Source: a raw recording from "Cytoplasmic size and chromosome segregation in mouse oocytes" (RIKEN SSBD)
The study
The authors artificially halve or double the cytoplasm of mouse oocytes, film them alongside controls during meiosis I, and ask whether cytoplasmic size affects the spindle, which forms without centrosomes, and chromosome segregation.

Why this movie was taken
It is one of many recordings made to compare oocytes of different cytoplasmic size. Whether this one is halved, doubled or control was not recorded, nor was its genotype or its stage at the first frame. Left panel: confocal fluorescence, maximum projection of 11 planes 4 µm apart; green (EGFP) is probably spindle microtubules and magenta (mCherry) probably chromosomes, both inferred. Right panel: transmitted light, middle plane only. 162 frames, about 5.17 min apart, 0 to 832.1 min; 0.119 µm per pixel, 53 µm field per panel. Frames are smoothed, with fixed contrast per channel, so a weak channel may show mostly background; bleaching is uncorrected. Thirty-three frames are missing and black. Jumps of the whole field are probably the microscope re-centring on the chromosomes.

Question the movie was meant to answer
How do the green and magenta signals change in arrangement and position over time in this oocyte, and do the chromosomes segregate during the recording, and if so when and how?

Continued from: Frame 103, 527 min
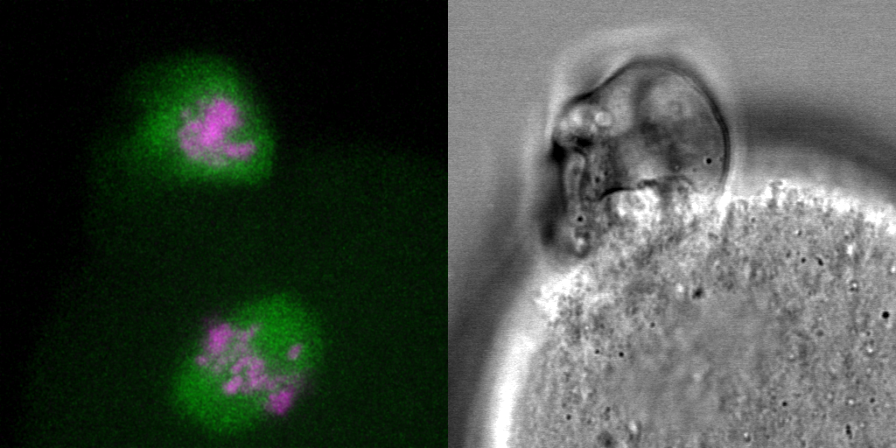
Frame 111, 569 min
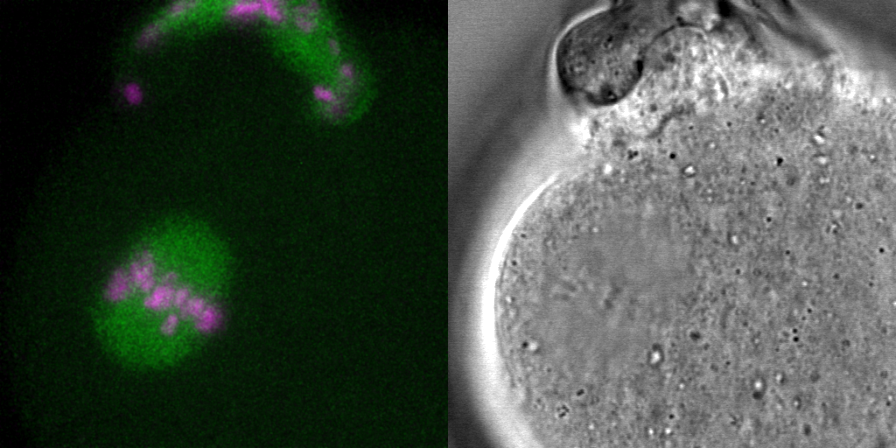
The oocyte's meiosis II spindle is aligning its dyads while the polar body, lacking an evident spindle, lets its chromosomes scatter. The dyad band is ragged at 543 to 548 min but narrower by 569 min, crossing the middle of a broad bipolar spindle about 19 µm long. Kinetochore attachments and chromokinesins probably centre the dyads. One or two sit just off the plate, so this is near metaphase II, 2.6 to 2.9 h after anaphase I onset. The plate's nearest projected cortical distance falls from about 19 to 14 µm, but cell rolling could explain that.

The polar body flattens from a dome into a crescent over the oocyte. Its chromosome cluster, intact at 532 min, strings out by 543 min and spans at least 24 µm by 569 min, one body lying alone at the tip. With little to anchor them, chromosomes probably drift with the deforming cytoplasm; this is not another segregation. A long edge beneath the polar body at 543 to 548 min suggests a membrane boundary, without proving abscission.

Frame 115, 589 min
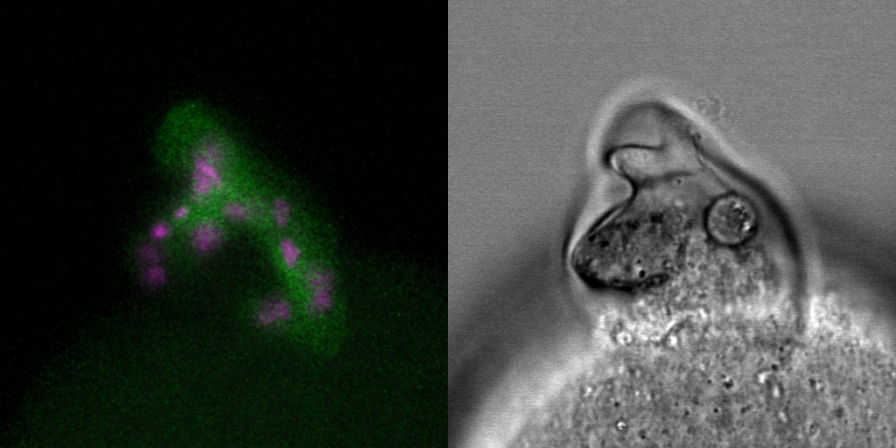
The oocyte has probably reached metaphase II: by 574 min its dyads form an almost straight plate about 14 µm wide across an 18 µm bipolar spindle, with no clear stragglers. The plate holds through 579 min without sister separation, then leaves the field, so lasting arrest cannot be judged. Its projected distance from one polar-body chromosome grows from about 24 to 30 µm (569 to 579 min), while it stays roughly 13 to 14 µm from the cortex, suggesting that spindle and polar body shift around the oocyte surface relative to each other, or a change in tilt.

The polar body's chromosomes disperse further, from an arched string into about a dozen resolvable clumps spread over 20 µm in a diffuse microtubule-marker haze, consistent with loss of spindle anchorage. Its full height, about 28 µm, now shows that the flattening I described at 569 min was at least partly cropping. The folded surface, chromosome-free apex and persistent 6 µm granular sphere may reflect early fragmentation, but separate compartments are unproven.

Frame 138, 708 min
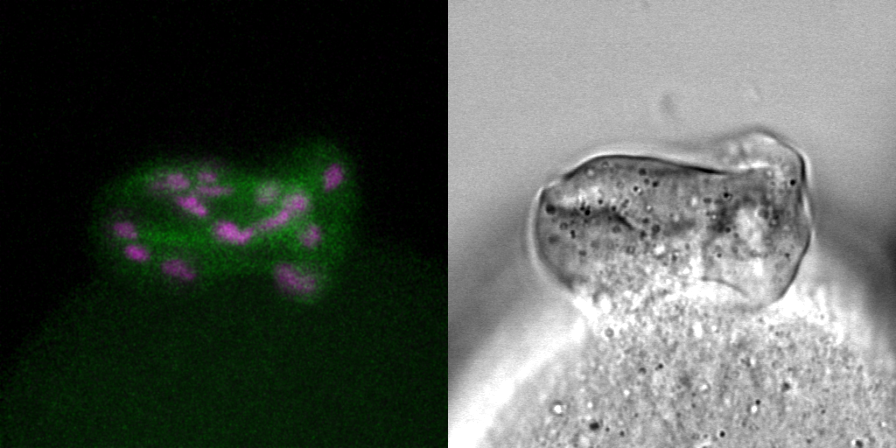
The polar body settles into a broad cap over the oocyte and mixes its unanchored chromosomes, with no new segregation. It stays peaked and folded to 615 min, about 30 µm tall, then drops to roughly 22 to 24 µm by 651 min and 17 to 18 µm by 687 min while spreading sideways. By 708 min a small lobe rises again. Weaker or uneven cortical contraction probably lets it spread, though rolling could contribute.

About a dozen chromosome clumps change neighbours throughout, forming no plate or visible nucleus. A band of microtubule-marker signal crosses the cap by 630 min, and near-parallel streaks are clearest from 666 to 708 min, perhaps loose bundles or cytoplasm squeezed between clearer regions, but not a bipolar spindle.

Chromosomes enter the formerly empty apex by 610 min, and the dark side lobe opens out by 651 min. Both weaken my suggestion of early fragmentation. The granular sphere stays sharp to 641 min, then blurs but remains in place to 708 min. From 641 to 666 min it coincides with a round compartment about 9 µm across that contains no chromosomes and little microtubule marker, so it is probably a vacuole-like inclusion rather than a chromosome-bearing fragment.

The meiosis II spindle stays out of view, so arrest cannot be judged.

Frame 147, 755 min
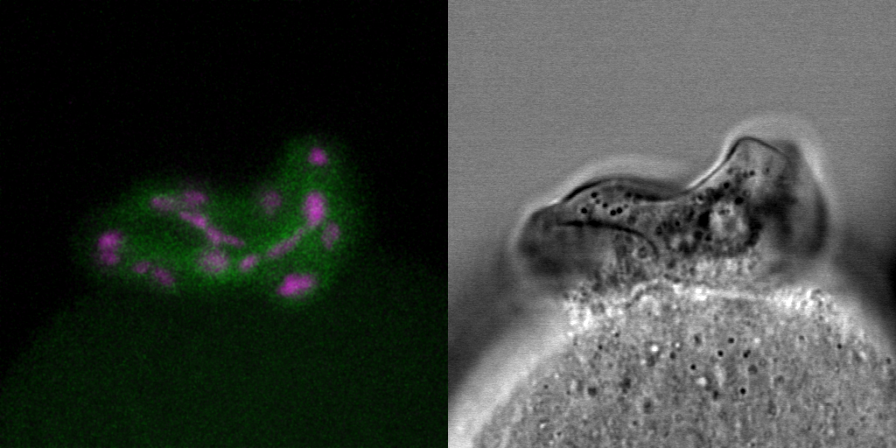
The polar body keeps deforming, but its chromosomes now mostly ride along rather than mix, and nothing segregates. The small lobe seen at 708 min is a tall, rounded horn by 734 min with one chromosome clump in its tip. It then persists to 755 min while the rest of the cap sinks slightly. Unequal cortical tension probably drives cytoplasm and chromosomes into the horn, though rolling could exaggerate it. From 734 min the clumps largely keep their neighbours, and several form two strings meeting near the cap's middle. With no poles evident, crowding or residual microtubules seem likelier than alignment.

The microtubule-marker streaks lose contrast after 708 min, but a broad curved band still runs along the cap's lower side toward the horn at 755 min. Loose bundles may persist, or cytoplasm may be crowded there. A marker-poor, granule-poor area lies beneath a lengthening internal crease, suggesting a fold or clear compartment shaping the band.

A thin, uneven edge now runs along much of the polar body's base. This strengthens the case for a membrane boundary, but focus may contribute and abscission remains unproven. The meiosis II spindle remains out of view.

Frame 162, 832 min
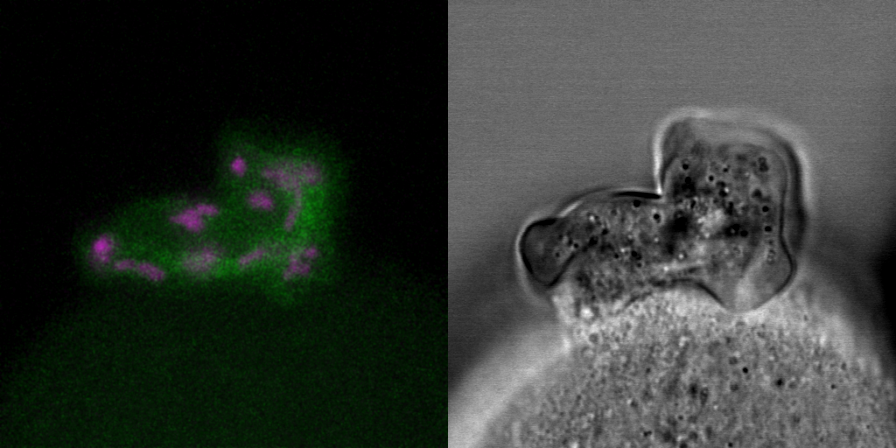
The polar body redistributes its contents into the horn, which becomes a broad, square-shouldered head by 832 min, without another segregation. The head rises from about 18 to 23 µm as the whole cap narrows from roughly 37 to 34 µm, and the notch beside it sharpens. Uneven cortical tension probably drives cytoplasm and granules into it, though rolling may contribute. The head's clear outer rim and the changing flap at the opposite end suggest organelle-poor, bleb-like cortex, so the internal crease was probably a surface fold.

The chromosome clumps mostly keep their neighbours to 817 min, then several crowd beneath the head's top. One string folds into a clump by about 796 min, which argues against alignment. Microtubule-marker signal thickens along the head's outer flank, but forms no bipolar spindle.

A sharp, arched edge beneath the head strengthens the case for a membrane boundary, without proving abscission. The recording ends with one observed segregation, anaphase I; the meiosis II spindle is out of view, so its continued arrest remains unknown.

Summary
This mouse oocyte dismantles its nucleus, builds a spindle without centrosomes, divides very unequally, then builds a second spindle. Germinal vesicle breakdown falls at 10 to 16 min, and bivalents individualize by 62 min. Microtubules form a ball with bivalents mostly around its margin (98 to 134 min), then a probably bipolar spindle by 171 min. Bivalents gather into a plate by 326 min, probably through kinetochore attachments and motors, and later loosening is mostly explained by tilt.

Anaphase I begins between 398 and 413 min. The sets move about 27 to 28 µm apart by 444 to 465 min, probably by midzone sliding, while a furrow squeezes the central spindle and shifts toward the oocyte's chromosomes. Its halves part by 491 min, with the sets 31 µm apart, although membrane abscission is unproven. The oocyte assembles a bipolar meiosis II spindle by 527 min and a plate by 574 min, without nuclear re-formation. The polar body loses its spindle remnant, and its chromosomes scatter as it deforms until 832 min.

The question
The movie answers the question clearly for whether and roughly when chromosomes segregate, and partly for how. One set at 398 min becomes two by 413 min, about 6.4 to 6.7 h after germinal vesicle breakdown; two missing frames hide the onset. By 434 min one set lies in the protrusion, and 465 min shows both sets joined by a pinched central spindle. Which early set this is cannot be traced, because the spindle and protrusion reorient between 424 and 429 min. No laggard or bridge is visible from 418 min, but earlier ones could be missed and equal chromosome counts are unproven. No second segregation appears, although the meiosis II spindle leaves view after 579 min. The curvature of the divided oocyte suggests a diameter of roughly 70 to 80 µm, against about 57 µm in one smaller oocyte of the series. This hints that it was not halved, but only a partial outline is visible and no conclusion about size effects follows.

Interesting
1. The spindle enters anaphase still some way from the cortex: the chromosomes' projected distance falls only from about 20 µm at 217 min to 14 to 15 µm at 398 min, and part of that is the outline narrowing. Most outward movement comes after anaphase starts. In other mouse oocytes, Cdk1 loss triggers such late, actin-driven movement, which can compensate for failed earlier migration [PMC6168559]. Here the polar body nevertheless spans 34 to 37 µm, against about 23 µm in one companion recording. I have moderate confidence in the distances, low in the cause. Three-dimensional membrane imaging across sizes, with formin perturbation timed to anaphase, would test it.

2. The oocyte rebuilds a bipolar spindle within about 35 min of the halves parting, whereas its polar body keeps only microtubule-marker haze and bands. This is not a fixed rule: in one companion recording the polar body gathers microtubules around its chromosomes, while in another they scatter in haze. Cdk1 activity, organizing centres or cell shape may differ. The contrast is fairly certain, its cause a guess. A Cdk1 sensor and pericentrin labelling could distinguish these.

3. The polar body blebs and reshapes for hours while its chromosomes disperse, whereas the polar body of one companion rounds into a smooth sphere. Unstable cortical tension may stir unanchored chromosomes, or early degeneration may drive both. The behaviour is clear, although rolling may exaggerate it. Myosin imaging, acute blebbistatin after cytokinesis, and caspase and membrane-integrity reporters would help.

